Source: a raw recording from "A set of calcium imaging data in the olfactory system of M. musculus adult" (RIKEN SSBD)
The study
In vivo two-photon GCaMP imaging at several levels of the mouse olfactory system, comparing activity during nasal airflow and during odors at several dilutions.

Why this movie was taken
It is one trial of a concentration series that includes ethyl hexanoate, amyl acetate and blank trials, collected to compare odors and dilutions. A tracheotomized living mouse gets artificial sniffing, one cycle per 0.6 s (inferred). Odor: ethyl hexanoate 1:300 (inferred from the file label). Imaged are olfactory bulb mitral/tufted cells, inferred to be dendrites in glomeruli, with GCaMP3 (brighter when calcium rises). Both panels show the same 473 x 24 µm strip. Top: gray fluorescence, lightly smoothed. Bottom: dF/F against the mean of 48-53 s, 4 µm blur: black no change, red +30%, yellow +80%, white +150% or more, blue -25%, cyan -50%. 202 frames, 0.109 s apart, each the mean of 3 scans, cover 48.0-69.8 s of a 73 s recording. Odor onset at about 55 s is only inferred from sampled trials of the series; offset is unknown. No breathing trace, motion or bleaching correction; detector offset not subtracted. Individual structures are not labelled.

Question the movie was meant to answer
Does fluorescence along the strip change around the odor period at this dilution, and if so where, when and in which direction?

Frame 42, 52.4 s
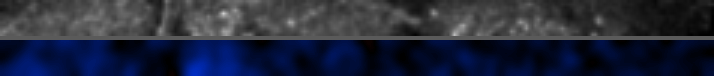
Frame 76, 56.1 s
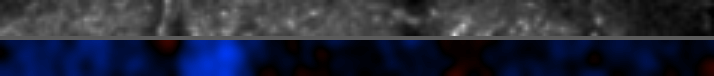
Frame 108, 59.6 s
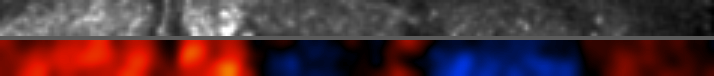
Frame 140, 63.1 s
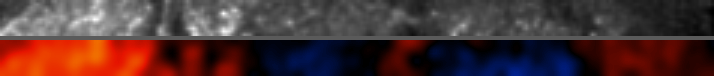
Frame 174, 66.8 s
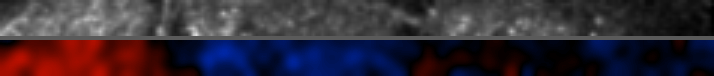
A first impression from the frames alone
Odor suppression stops at sharp borders and is deepest on a discrete bright structure. Seen: from about 57.3 s calcium falls in a block with abrupt limits, bounded on one side by the gap and on the other by brightening neuropil. Inside it the drop is uneven. The strongest and most persistent loss is at a streak that was among the brightest structures there (it stands out in fluorescence at 56.1 s) and that dims in fluorescence during odor. The same spot dipped briefly at 48.1 s. Inference: the block is probably one glomerulus, and one dendrite or tuft within it may carry most of the airflow-driven calcium, leaving more to lose. Diffuse inhibition alone would not predict such a sharp edge or such a local focus.

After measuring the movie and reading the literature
Odor silences a glomerulus-sized patch, deepest on one streak
In one mouse, in three of three ethyl hexanoate movies, the odor dims a sharply bounded, roughly glomerulus-sized patch of the olfactory bulb and nearly stops its airflow rhythm, and each spot dims roughly in proportion to how strongly it had been pulsing with the airflow.

What could not be tested comes first. There is no calcium-insensitive label, no glomerulus label, no recording of sensory input and no second mouse. The cause of the suppression is therefore unknown, and all counts are movies of one field.

Under artificial sniffing this strip pulses with every 0.6 s cycle. In 3 of 3 ethyl hexanoate movies one patch about 95-100 µm wide nearly stops pulsing and darkens while neighbours brighten, with borders at the same positions. The blank lacks it (1 of 1). Fluorescence falls below the ordinary cycle trough, and the rhythm returns afterwards. Averaging, enlargement and display blur smooth this picture but cannot create an odor-dependent block. Sideways movement is about 0.2 µm or less; depth movement is unlikely, but landmarks are not perfectly stable.

The streak is real: it loses more than any same-sized patch farther along the block in 3 of 3 ethyl hexanoate movies. The dip at 48.1 s is just a sniff trough.

The first reader's test was run. Loss matches pre-odor sniff amplitude pixel by pixel after removing brightness: 0.79-0.84 within trials, 0.70-0.79 with no shared frames, and 0.52-0.62 using the blank trial's amplitude (shift-null maximum 0.29). Loss per unit amplitude in the streak is ordinary. So it had more to lose; ethyl hexanoate does not single it out. It may simply be better focused. Against exclusivity, a weaker relation occurs in the blank (0.36) and in the mid-region at 1:2700 (0.43). That one dendrite carries most of the airflow calcium is not supported.

One result does not fit plain contrast. In the single amyl acetate movie the block resumes its rhythm after about one sniff while the streak stays low (-0.17 against -0.05), more than any comparable patch for its amplitude. I first thought a phase lead in 5 of 5 movies also marked the streak as separate. Matching rows and brightness weakens this: the lead is clear in 3 of 5 and near zero within error in amyl acetate. A sister mitral/tufted process remains possible, about 25%.

The nearest paper opened is PMC8059884, which reports suppressed mitral/tufted glomeruli, usually with suppressed glutamate input. PMC6597857 already links visible suppression to baseline activity, and PMC5890244 reports diverse sister cells. What is left is the within-patch loss map and one unreplicated amyl acetate case. The probable source, Iwata 2017, could not be opened, so it may already show this.

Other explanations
1. Contrast: the streak is better in focus or has more active GCaMP over fixed background, so amplitude and loss scale together. For: amplitude and F0 correlate 0.82-0.93; loss/amplitude not special. Against as the whole story: amyl acetate selectivity. About 55% as the reason for the deeper Ehx dF/F; compatible with the best explanation.
2. Separate mitral/tufted process, sister cell or neighbouring unit. For: phase lead over row-matched rest in 5 of 5 movies (11.7-25.0°), largest of all patches in 4 of 5; Aa loss/amplitude 1.36 beyond other patches (-0.60 to 1.11), 1 of 1 movie. Against: versus row-matched bright pixels the lead is clear in only 3 of 5 (15.5-19.8°); blank 5.6±2.5°, Aa 4.2±3.6°, so it is absent in the very movie that shows selectivity. About 25%.
3. Cause: reduced sensory drive vs lateral inhibition. PMC8059884 found suppressed MT calcium nearly always with suppressed glutamate. Untested; about even.
4. Motion/focus under 5% for the block: odor-specific, rhythm stops and returns. Depth not fully excluded for the streak.
5. Bleaching/drift under 3%: blank falls ~3-5%.

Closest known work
Nearest opened: PMC8059884 (passages): individual MT glomeruli with suppressive responses, usually with matching glutamate suppression; no within-glomerulus loss-versus-amplitude map found in the passages read.
PMC6597857 (opened, passages): artificial inhalation; detecting MTC suppression depends on baseline activity. Same principle between cells; here within a patch.
PMC11908152 (opened, passages): MTC glomeruli suppressed beside excited ones across concentrations; whole-glomerulus measurements, awake.
PMC5890244 (opened, passages): sister MT cells differ in polarity and timing; cites Dhawale 2010, Kikuta 2013 (not opened).
PMC6367436 (opened, passages): strong lateral inhibition mostly in early-phase cells.
PMC13116878 (opened, passages): airflow-driven basal glomerular map.
PMC3610170 (opened, passages): sniff-locked glomerular M/T signals, anesthetized vs awake.
PMC10957668 (opened, passages): nothing relevant.
PMC6474342 (Economo 2016): tried, not open; by title probably very close for glomerular suppression.
Left as new: a pixel map, within one suppressed patch, of loss against airflow amplitude, and one amyl acetate trial with a selectively suppressed streak.

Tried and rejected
Sideways motion: rejected. Depth drift: only weakly rejected; landmarks not uniformly flat. 48.1 s dip as special: rejected. Streak specially inhibited by ethyl hexanoate: rejected. Calcium merely parked at the trough: rejected. Shared frames making the amplitude-loss match: rejected by disjoint frames and by the blank trial. Smoothness: shift null ≤0.37. Unsupported: amyl acetate loss vs Ehx300 amplitude without the streak, partial 0.19. Row scan delay as source of the lead: row matching leaves it against the whole rest but lower-vs-upper rows differ by 2-13° (rest) and -1 to 7° (mid), so small leads are not trusted. Averaging 3 scans (0.109 s, about 5.5 samples per cycle) damps the rhythm equally everywhere and cannot make a spatial block. The excerpt starts at 48 s, so slower earlier baseline is unseen. 3x enlargement, display smoothing and 4 µm blur widen edges and smooth maps, which can raise pixel correlations; they cannot create the block or the odor dependence.

